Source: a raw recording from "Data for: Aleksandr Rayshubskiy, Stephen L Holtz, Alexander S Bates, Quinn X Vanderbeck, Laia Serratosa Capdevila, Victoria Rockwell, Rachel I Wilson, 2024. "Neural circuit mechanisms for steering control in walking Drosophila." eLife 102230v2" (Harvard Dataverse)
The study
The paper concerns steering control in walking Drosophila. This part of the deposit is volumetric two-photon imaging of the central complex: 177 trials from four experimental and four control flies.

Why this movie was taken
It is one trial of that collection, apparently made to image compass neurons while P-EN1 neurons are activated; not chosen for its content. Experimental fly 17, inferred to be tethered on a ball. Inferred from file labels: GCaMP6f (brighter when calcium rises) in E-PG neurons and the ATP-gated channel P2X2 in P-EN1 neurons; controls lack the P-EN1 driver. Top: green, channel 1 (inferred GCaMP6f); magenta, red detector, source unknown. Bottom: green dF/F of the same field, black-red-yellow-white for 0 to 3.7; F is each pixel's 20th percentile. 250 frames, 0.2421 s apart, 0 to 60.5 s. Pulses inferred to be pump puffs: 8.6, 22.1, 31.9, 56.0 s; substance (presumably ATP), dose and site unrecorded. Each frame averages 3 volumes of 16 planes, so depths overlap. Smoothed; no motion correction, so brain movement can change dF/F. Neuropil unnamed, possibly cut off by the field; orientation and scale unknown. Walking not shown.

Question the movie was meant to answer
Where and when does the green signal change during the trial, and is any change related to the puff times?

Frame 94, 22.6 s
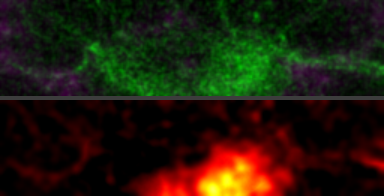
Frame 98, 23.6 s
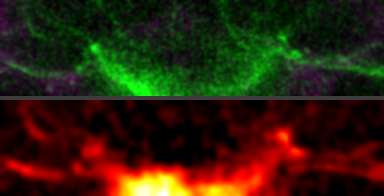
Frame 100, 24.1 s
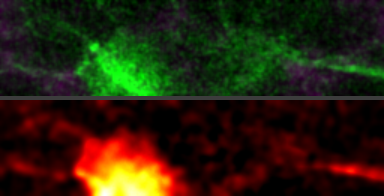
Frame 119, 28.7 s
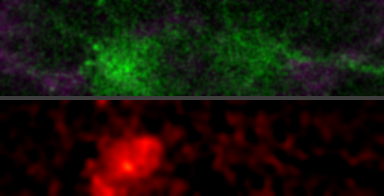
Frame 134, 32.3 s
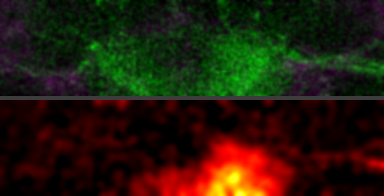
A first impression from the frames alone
The handover may be a return: the puff displaces the compass bump and it then goes back to the sector it held before. Seen: before puffs 2, 3 and 4 the E-PG bump was in the first flank (21.3 to 22.1 s, 31.1 to 31.6 s, about 55.6 s). After each puff it appeared in the second flank, then came back to the first flank about 1.5 to 2 s after the puff and stopped there. The outward step looks like a jump, while the return looks like a rotation along the cut-off edge. The notes treated stage two as onward drive and did not compare it with the starting sector. Established: walking flies can steer to restore a heading when the compass signal is displaced. Inference: P-EN1 drive may impose a false heading, and a compensatory turn, or sensory anchoring to the true heading, may bring the bump back. Puff 1 is a weaker case, because its starting bump was faint and wandering. Competing accounts are ATP spreading to other P-EN1 cells in sequence, P2X2 desensitisation, or a fixed two-site drive that ignores the starting position.

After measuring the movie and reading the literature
Fly's compass jumps, then sometimes comes back
A brief chemical puff knocked the fly's internal compass signal to another part of its ring, and at two of four puffs here it came back to its starting place within about two seconds; the source paper already reports such returns and explains them by the fly turning, which this movie cannot test.

Two tests matter most and neither supports the claim here. The fly's turning is not in the data, so a compensatory turn cannot be seen. And where the bump ends is not predicted by where it began within a fly (permutation p = 0.32-0.76 over five windows), though starts vary little in two of the flies.

What is seen is simpler. At 4 of 4 puffs the E-PG bump appears at the lower right of the ring, 304-311 deg in image angles, within about half a second. At puff 3 old and new bumps coexist for one frame, which is a jump at this frame rate. It then passes along the cropped lower edge and reaches the left flank about 1.2-1.9 s after the puff.

That passage is a return at 2 of 4 puffs. Puffs 3 and 4 began at 209 and 214 deg and settled at 200-215 deg. Puff 2 began faintly near 125-142 deg and settled 70-100 deg away. Puff 1 began near 35 deg and ended in the same left flank. All four ends lie within about 22 deg, as a preferred landing sector or stable goal would give. But this pattern was noticed afterwards, is marginal against bright no-puff moments (p = 0.017-0.059), and is absent from the same fly's other trial.

Across four experimental movies the jump appears at 16 of 17 puffs. The bump is within 30 deg of its start 3.25-4 s later at 7 of 17: 2/4, 0/5, 1/4 and 4/4 by movie. At no-puff times the phase matches itself over the same interval 31% of the time, and at 4 s the puff figure falls to 4 of 15 against 30%. So these movies do not show returns above base rate, though a bump displaced by about 100 deg has further to come than an undisturbed one. In favour, returns run opposite ways in flies 17 and 23, each toward its own start.

Brain motion is too small to matter. Averaging 16 planes and three volumes, and the cropped ring, could blur rotation into a two-lobed handover, but could not create a shift between flanks.

The source paper, PMC12279373, describes this experiment and this result: a jump to a consistent location, then a compensatory turn returning the bump in 40% of trials, with turn direction matched to jump direction and DNa02 firing beforehand. Its controls that jumped returned 35% of the time. The first reader's interpretation is therefore the published one. It probably holds for some returns on the strength of the authors' walking data, but it is untested in this movie. Nothing in the claim is new. The open question is whether landing can be independent of the start, which needs all trials with ball yaw.

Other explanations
1. Preferred end sector whatever the start (circuit relaxation, ATP reaching other P-EN1 cells in sequence, P2X2 kinetics): about 25% for this movie. For: 4 of 4 ends within about 22 deg here and 7 of 9 fly-17 puffs ending in 165-255 deg. Against: 2 of 9 fly-17 puffs end near 350-0 deg; no clustering in fly 17 trial 19 (p = 0.3-0.8), and none convincing in flies 19 and 23; the authors say dye stayed in the bridge.

2. Return to a stable goal, not the pre-puff heading: about 15%. It fits puffs 1 and 2. Against: outside 8 s after puffs the bump is in 165-255 deg only 27% of the time, chance for a 90 deg window.

3. Coincidental wandering: about 12% for this movie, higher for single returns elsewhere. For: no clear excess over base rate; 35% return in the paper's jumping controls. Against: similar timing at 4 of 4 puffs here.

4. Re-anchoring to a visual cue: about 2%; the searched terms are absent from the source text, which does not prove there was no cue.

5. Imaging artefact: about 1% for the whole shift. Averaging 3 volumes and 16 planes, smoothing, and the cropped lower ring could produce the two-lobed crossing frames, blur jump against rotation and bias angles near 270 deg. They cannot move a bump about 100 deg between flanks.

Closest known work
PMC12279373 (opened): the nearest paper, and the same experiment. Same: P-EN1/ATP jump to a consistent site, then return in a fraction of trials. Different: it has walking and DNa02 recordings, which this movie lacks. Nothing in the first reader's claim is left as new. What I did not find in the passages read is a test of whether the end sector depends on the start within a fly.
Green et al. 2019: cited by the source as the earlier report of jump and compensatory turn; not read (an id recalled from memory was not in the open collection).
PMC10881393 (passages opened): virtual rotation moves the E-PG bump about 90 deg while an FC2 goal bump stays. Visual, not P-EN1, displacement.
PMC10881397 (passages opened): flies correct cue jumps; P2X2/ATP there is in PFL2 cells.
PMC5440168 (passages opened): P-EN activation with E-PG imaging for connectivity; no return test in the passages read.

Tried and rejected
Motion by red-channel registration: too small. Within-fly permutation of start against end: no convincing relation. Return rate against no-puff base rate, three tolerances and three windows: no clear excess. At 22.5 deg it is 6/17 and 7/17 against 20-24% but 4/15 = 27% against 20% at 4 s; at 45 deg 7/17, 9/17 and 5/15 against 38-42%. End clustering in all four movies: only this movie clusters consistently; fly 23 reaches p = 0.044 in one window and loses it against bright moments. Four ring geometries: same. Controls: weak signal. Rotation against cross-fade in the return: undecidable with the ring cropped. Searches for an earlier open P-EN1 jump-and-return paper: none found. Not run: ball yaw, unavailable.

